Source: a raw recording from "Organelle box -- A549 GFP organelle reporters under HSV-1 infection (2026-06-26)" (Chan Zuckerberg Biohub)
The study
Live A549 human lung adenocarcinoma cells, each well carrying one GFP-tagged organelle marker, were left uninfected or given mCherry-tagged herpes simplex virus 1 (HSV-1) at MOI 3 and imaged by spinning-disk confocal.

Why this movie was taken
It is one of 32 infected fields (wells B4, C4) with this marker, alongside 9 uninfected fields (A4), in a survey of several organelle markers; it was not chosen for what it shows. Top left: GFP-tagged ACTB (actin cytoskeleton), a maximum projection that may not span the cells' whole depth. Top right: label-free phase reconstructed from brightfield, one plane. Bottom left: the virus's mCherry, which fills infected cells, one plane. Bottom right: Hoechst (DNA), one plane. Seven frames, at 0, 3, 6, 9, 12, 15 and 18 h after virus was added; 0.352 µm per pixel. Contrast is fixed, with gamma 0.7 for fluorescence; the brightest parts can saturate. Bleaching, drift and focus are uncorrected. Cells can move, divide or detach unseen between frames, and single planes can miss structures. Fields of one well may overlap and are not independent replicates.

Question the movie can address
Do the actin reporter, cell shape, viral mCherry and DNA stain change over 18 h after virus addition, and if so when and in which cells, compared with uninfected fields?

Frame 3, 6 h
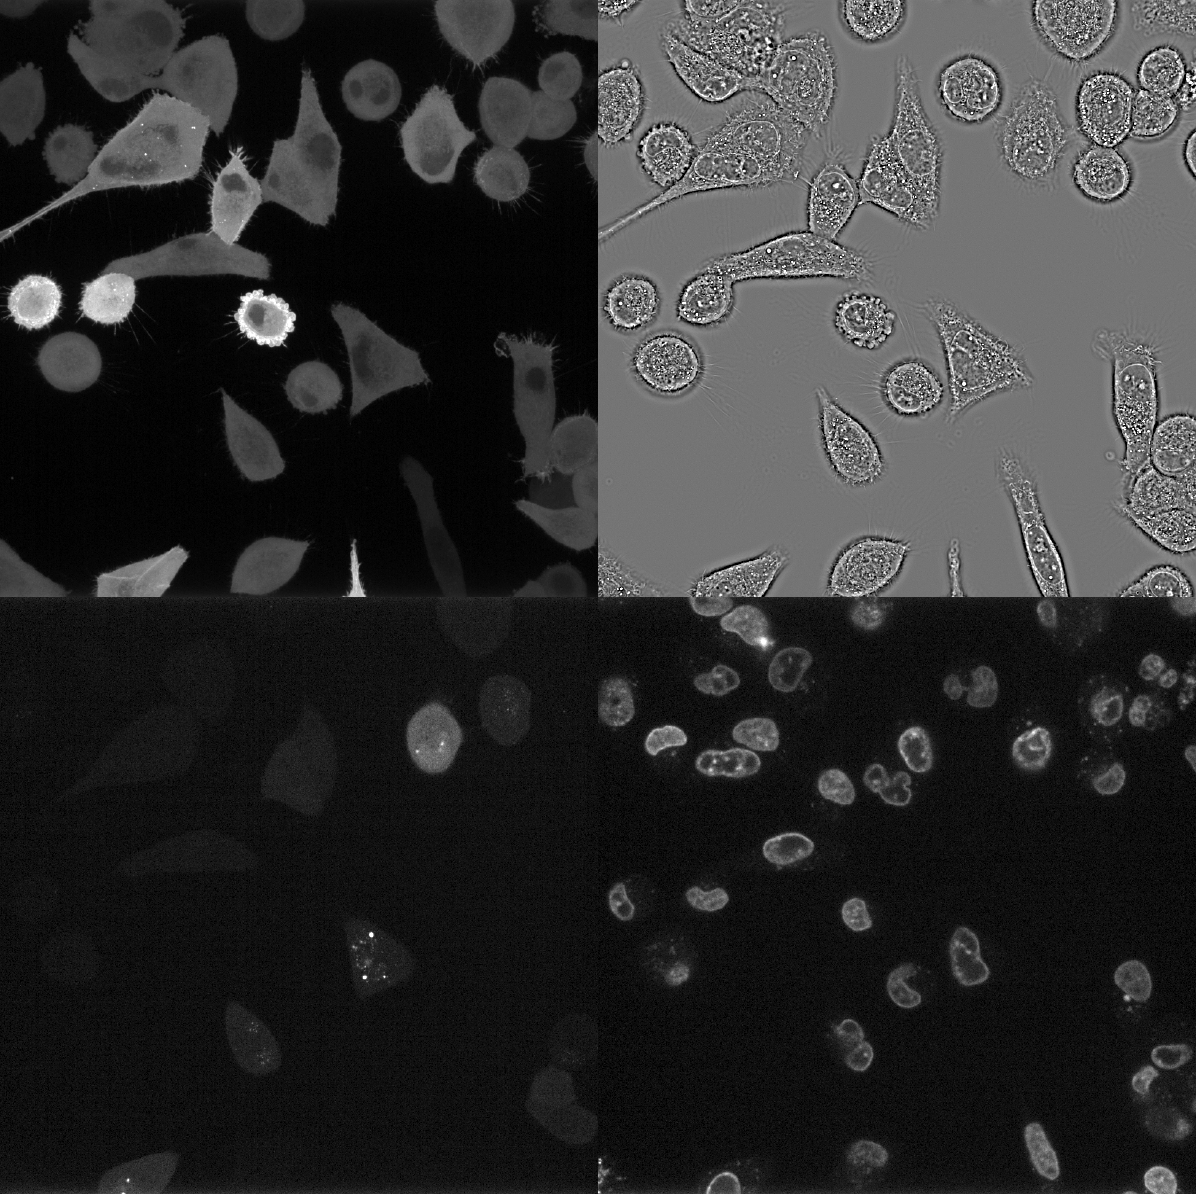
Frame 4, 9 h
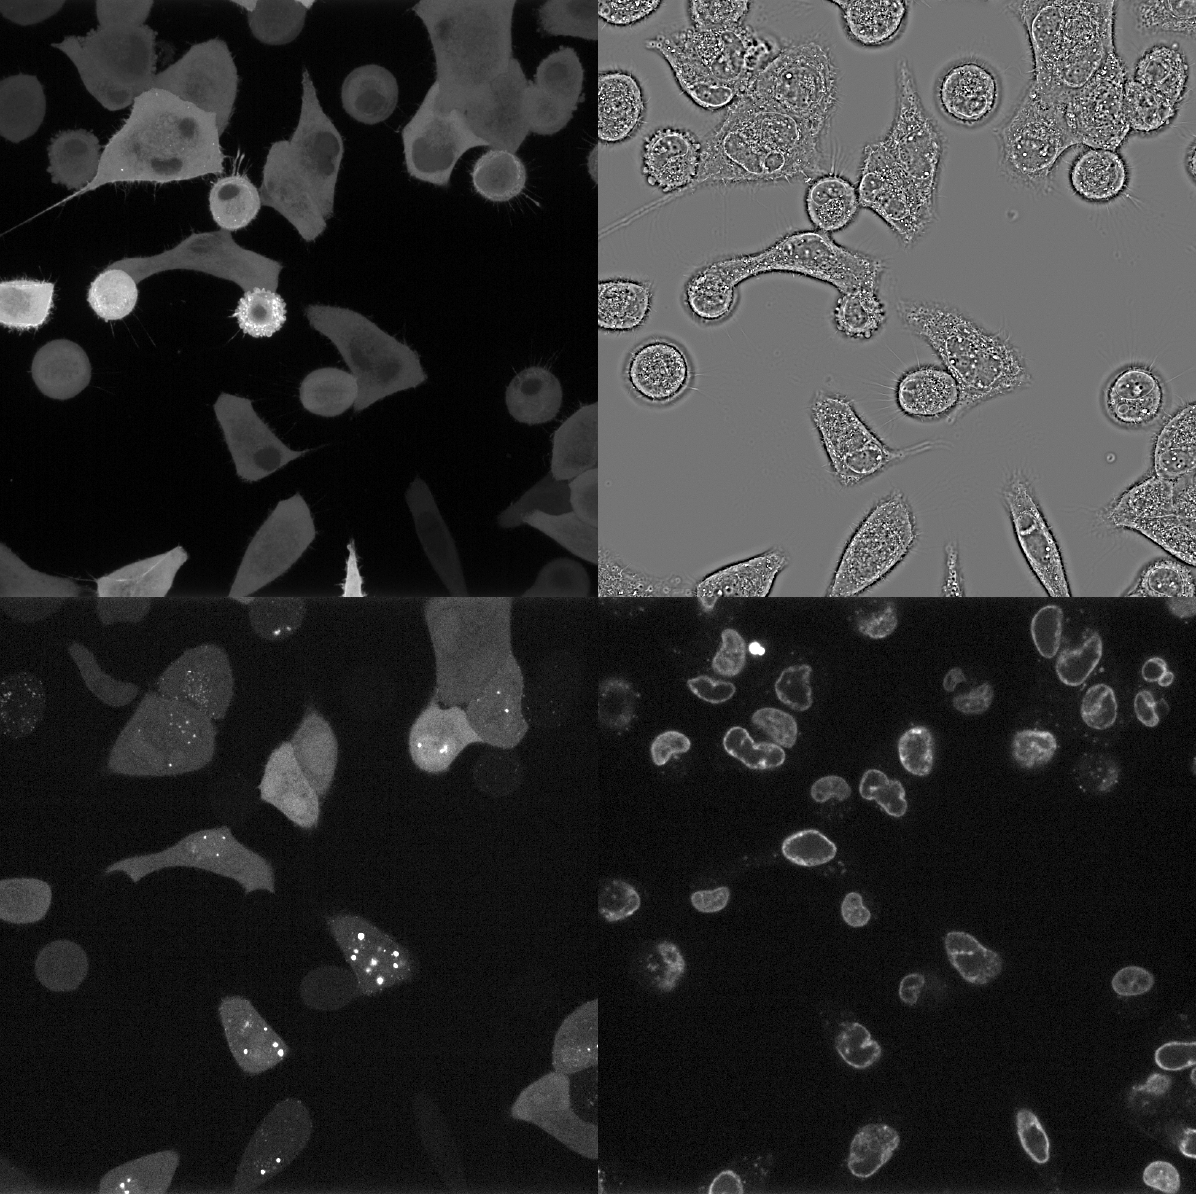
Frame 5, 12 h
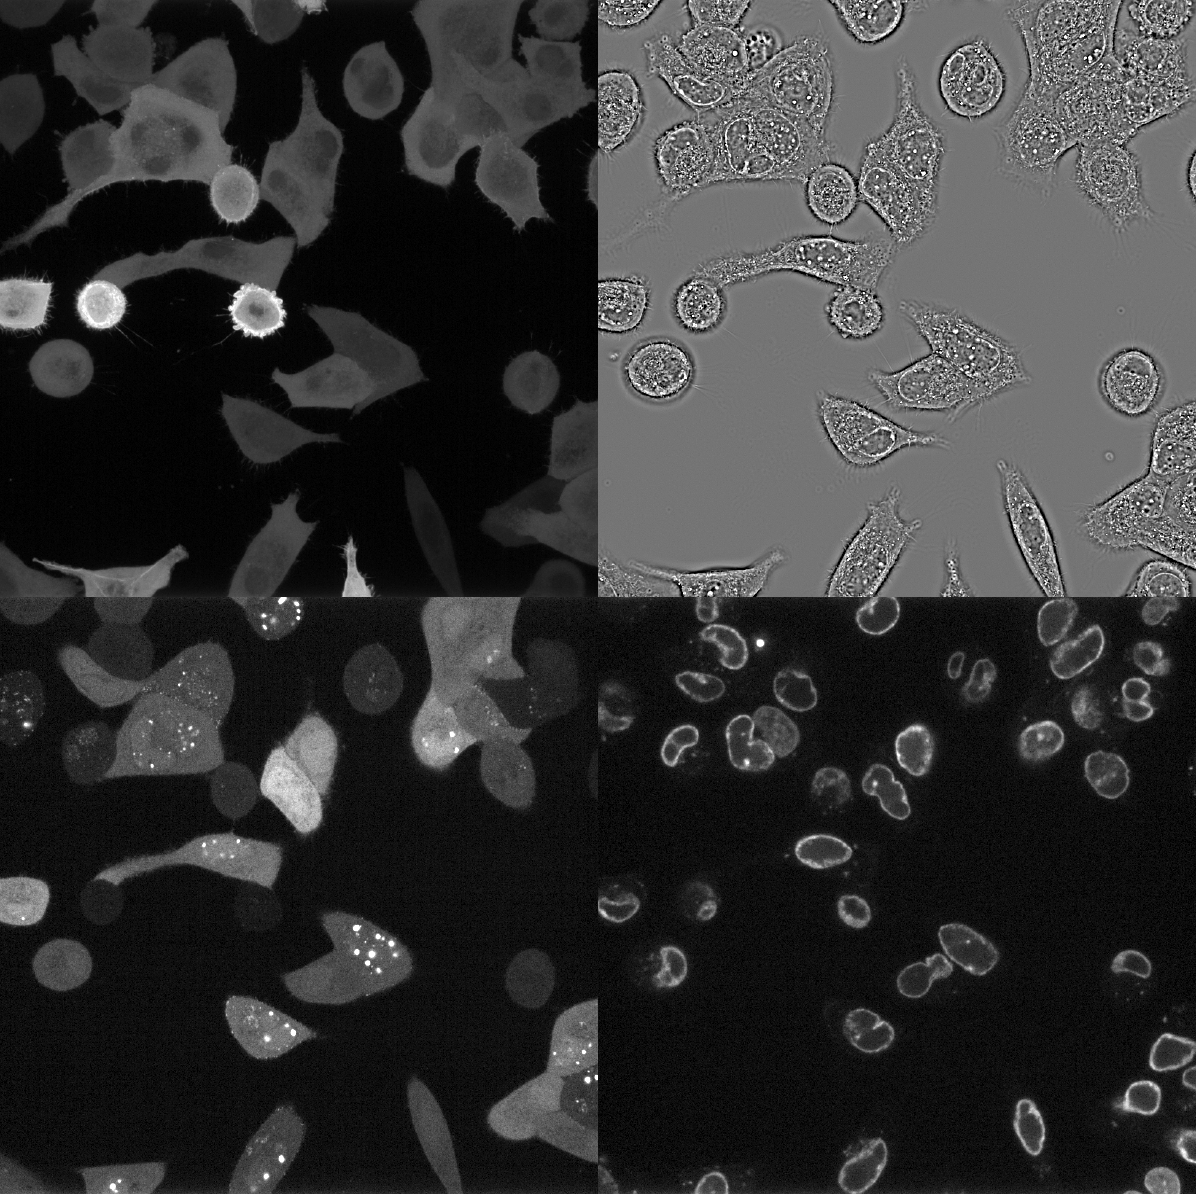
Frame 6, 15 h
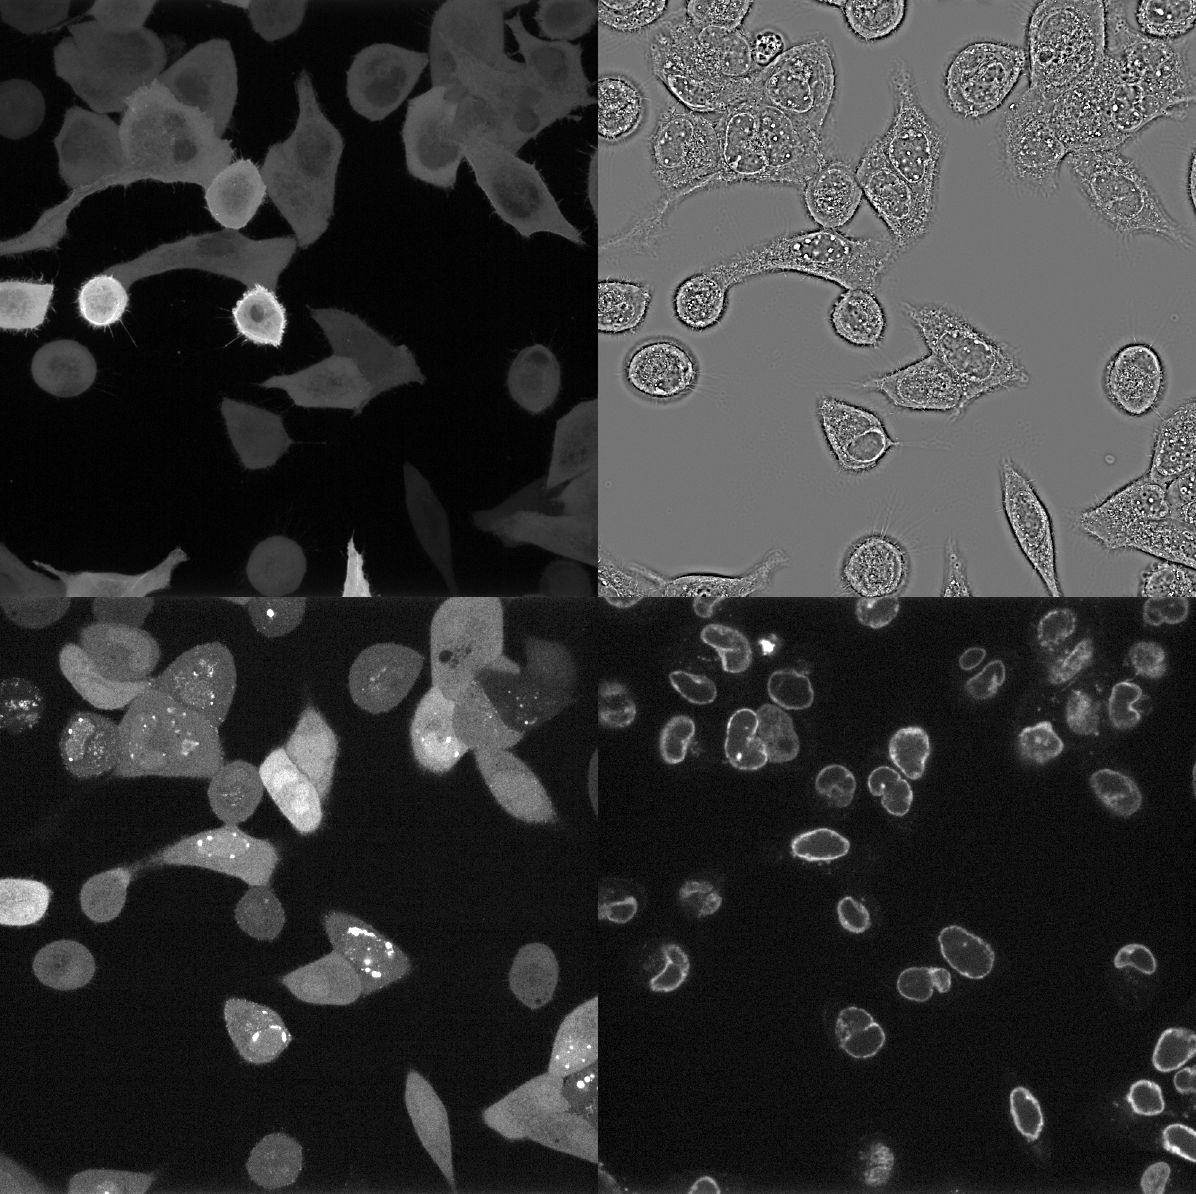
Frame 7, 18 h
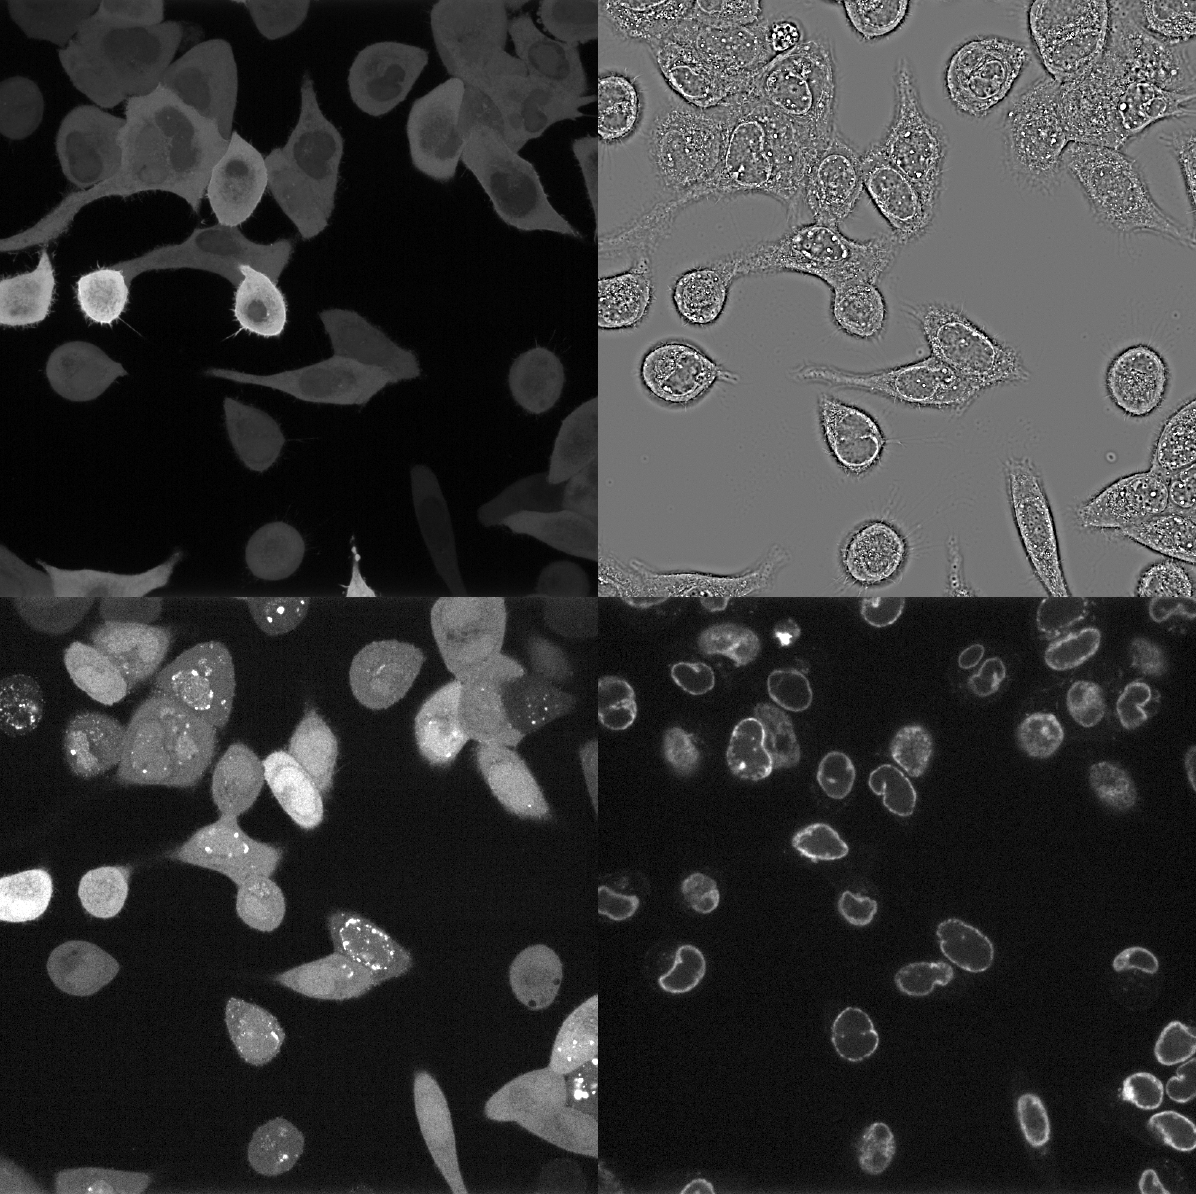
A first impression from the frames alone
Compact cells express late, and several respread as mCherry appears. Several round cells are dark or faint when flat cells are already positive. Some then flatten against neighbours while brightening between 9 and 15 h. HSV-1 infection usually rounds cells, so spreading during expression is the unexpected direction. Compactness may delay genome delivery or transcription, or one stress may cause both and then resolve. Several compact cells, including the one at the crescent's left tip, turn positive without respreading, so spreading is not required.

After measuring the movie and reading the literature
Some rounded infected cells flatten again
In fields given herpesvirus, lung cells contract over the first hours and some round cells later flatten while the viral reporter brightens, but a cell's compactness at 6 h did not predict when it turned positive in the four fields measured.

What failed comes first. The claim that compact cells express late does not hold beyond this field. Here, at 9 h, 7 round cells are dimmer than 14 spread cells (1.8 vs 27, p=0.015), and the gap is gone by 18 h; none of three other infected fields shows it. Shape at 6 h is the fairer predictor. In 50 linked cells it does not predict onset (rho 0.06, p=0.70), and outside the main field smaller cells lean earlier. Pooled 9 h shape gives weak support to the reader (area rho -0.21, p=0.047), which vanishes in positive cells outside this field.

The flattening is real. The cell beside the triangular cell is a disc at 6 and 9 h with mCherry 0 and 8; by 12 h it is flat, 1.65 times larger, at 40. The spiky cell grows 1.87-fold as its mCherry goes from 5 to 31. I scored 16 of 37 round, dim cells as clearly respreading, four per field; segmentation could link 12 and confirmed 10, while two measured smaller. The crescent-tip cell reaches 132 without spreading, as the reader said.

This sits on a wider contraction: covered area falls by 9 h in four of four infected fields and rises in two of two uninfected ones, at three GFP thresholds and in label-free phase. Bleaching and projection therefore do not explain it, though cell loss may contribute and controls come from one other well. Recovery is small in two fields and absent in two. The single mCherry plane does not look like the main cause of dim round cells: five measured cells fill 0.72-0.89 of their outline later, but 9 h was not tested. The 3 h sampling cannot order rounding and reporter in most cells: 19 of 37 round cells were already above the control ceiling at 9 h. Seven of 16 clear respreaders were above 3.5 while still round, so flattening is not required for the reporter to switch on.

One lead is left. By eye 19 of 21 later-positive cells enlarged at some point versus 0 of 7 never-positive. Six of the seven negatives are in one field, outside it the test has one negative, objective linking found only one negative, and five of 22 never-positive cells were spread anyway. I put it at 0.1. Cause is untested.

No paper accompanies the record. The nearest paper, PMC10374626, already found no correlation of HSV-1 expression with cell size; PMC6249643 shows contraction and recovery for vaccinia, without volume oscillation for HSV-1. What remains new is only the tracked round-to-flat change.

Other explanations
1. Compactness delays genome delivery or transcription: about 0.07. For: main field at 9 h, weak pooled 9 h trends. Against: no relation with 6 h area and opposite lean outside main; early compact cells exist (other3 id57 at 40 by 6 h; other4 id13 at 47 by 9 h). mCherry does not report genome delivery, so the mechanism cannot be tested here.

2. Respreading is tied to productive expression: about 0.1. For: by eye 19 of 21 scorable later-positive cells enlarged at some point (16 clear, 2 partial, 1 transient) vs 0 of 7 never-positive; 9 of 37 unscorable. Against: 6 of the 7 negatives are in one field; there it is 4/4 vs 0/6 (p=0.005), but elsewhere 15/17 vs 0/1 (p=0.17), so it is untested outside that field. The objective area test could not be run: only 1 negative cell was linkable (p=0.47 at 12 h). Five of 22 never-positive cells were large and spread at 9 h, so absence of reporter does not itself mean staying round. Scoring was only semi-blind; 2 positive cells stayed round.

3. Single mCherry plane misses rounded cells: about 0.05 as main cause. Against: 5 of 5 measured cells fill most of their outline later; some round cells are positive early. Not tested at 9 h.

4. Mitotic rounding and daughter respreading: unlikely for most; nuclei look interphase or marginated by eye, not counted.

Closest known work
Nearest: PMC10374626 (opened at passages). HSV-1 in fixed HeLa and A549 cells: cell size showed no correlation with HSV-1 gene expression; G1 cells were less likely infected, attributed to size and area for entry; one high-expressing subpopulation was smaller and rounder. Same: no scaling with size. Differs: fixed cells. Left as new: seeing individual cells go from round to flat while a reporter rises.

PMC6249643 (opened at passages): live HeLa. Vaccinia causes shrinkage and recovery cycles; HSV-1 did not cause volume oscillations, with CPE from 8-10 h. Same: contraction with recovery is a known kind of viral effect. Differs: volume, and vaccinia.

PMC6570482 (opened at passages): variable HSV-1 ICP4 onset between cells; no shape link in passages read.

PMC10165398 (abstract only): interphase rounding after partial adhesion loss; no infection.

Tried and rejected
First nuclear-seeded watershed oversegmented nuclei; replaced by closed-GFP watershed plus hand merging. Form factor misclassifies touching round cells, so area was also used. 9 h shape as predictor is partly concurrent with expression; 6 h linking added for 50 cells, only 7 and 8 in two fields. GFP level as confounder: rho -0.03. Objective area linking tried on all 37 cells: 16 positive and 1 negative linkable at 12 h, so it could not test positives against negatives. Not done: all 32 fields, full blinding, plane test at 9 h, cell-loss count, GFP-dim cells missed by the mask.

